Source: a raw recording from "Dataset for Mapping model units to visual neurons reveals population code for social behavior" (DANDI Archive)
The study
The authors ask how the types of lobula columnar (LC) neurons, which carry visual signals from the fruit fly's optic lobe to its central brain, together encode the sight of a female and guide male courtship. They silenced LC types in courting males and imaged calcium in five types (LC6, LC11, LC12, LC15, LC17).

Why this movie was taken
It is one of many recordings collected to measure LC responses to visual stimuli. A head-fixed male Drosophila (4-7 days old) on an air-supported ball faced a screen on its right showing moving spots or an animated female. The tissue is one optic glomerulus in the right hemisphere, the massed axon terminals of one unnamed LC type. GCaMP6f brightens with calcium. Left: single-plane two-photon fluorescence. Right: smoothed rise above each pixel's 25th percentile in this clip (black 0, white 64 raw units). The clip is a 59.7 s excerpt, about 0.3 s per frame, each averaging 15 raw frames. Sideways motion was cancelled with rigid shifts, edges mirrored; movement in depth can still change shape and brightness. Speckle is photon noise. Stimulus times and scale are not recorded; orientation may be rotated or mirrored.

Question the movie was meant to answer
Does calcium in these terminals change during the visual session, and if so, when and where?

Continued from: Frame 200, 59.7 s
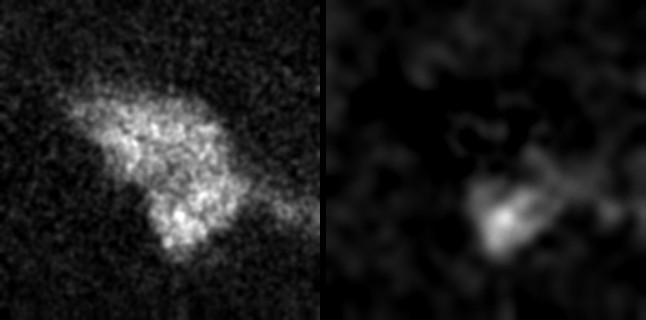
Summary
LC neurons each sample a small patch of the lobula and send axons to a shared glomerulus. When they depolarise, calcium enters the terminals and promotes transmitter release onto central-brain neurons, some of which guide courtship. GCaMP6f reports that calcium but not release itself.

For most of the minute these terminals were probably near rest. The best candidate for shared drive is a broad rise at 0.9 s that faded by 1.5–1.8 s. A second began at 31.8–32.1 s and took about 3 s to fade, and a third of similar size came at 55.8–56.4 s, understated because the background had darkened. Weaker candidates came at 49.8–50.4 s, also in a dark background, and around 36.3 and 39.9 s.

The commonest change was different. The lower lobe and neighbouring strand brightened together while the small lobe by the notch dimmed and the notch usually flattened (2.4, 4.2, 16.2, 18.0, 27.0, 42.3, 43.5–43.8 and 59.7 s), then the pattern reversed (6.3, 21.3, 24.0, 57.3 s). Calcium cannot reshape a neuropil this way, so the brain probably rocked in depth.

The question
The movie answers this partly. Calcium probably rose across much of the glomerulus at 0.9 s, when the upper arm's interior brightened by over a third, and by about a fifth to a quarter at 32.1–32.7 s and 56.1 s. The upper arm is the best witness, because it changes little during depth swings. At 0.9 s the rise was strong beside the notch and in the lower lobe; at 32.1 s it was strongest in the small lobe by the notch. Shape also changed around these onsets, so none is certain. The strong lower-lobe signals are mostly movement. Without stimulus times, no rise can be firmly tied to a visual feature.

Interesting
1. Two candidates, near 50 and 56 s, fall within the only two marked drops in background. Other recordings in this dataset show such drops, some with a glomerular rise. The background may include stray light from the screen, so the drops may mark dark stimuli that excite LC neurons. Confidence is moderate for the coincidence, low for the cause, and the 0.9 and 32.1 s rises had no such drop. Compare background with the stimulus log, then present dark looming discs and plain dimming separately.

2. The likely shared rises differ in decay, under a second after 0.9 and 56.1 s but about 3 s after 32.1 s. LC drive may have stopped abruptly in two cases and tapered off in the other. Confidence is low, since movement overlaps all three. Align repeated trials to stimulus onset, with a calcium-independent red marker to correct for depth.

3. The strand meets the lower lobe and rises and falls closely with it without changing width, while the small lobe does the opposite. The strand may be the axon bundle entering the glomerulus, and the brain's own movement, perhaps from walking or muscle contractions, may tilt the sampled plane between them. Confidence is moderate for the anatomy, fairly high for movement and low for its cause. Trace single labelled LC axons, image strand and lobe in fast volumes, and compare the swings with ball rotation and body video.

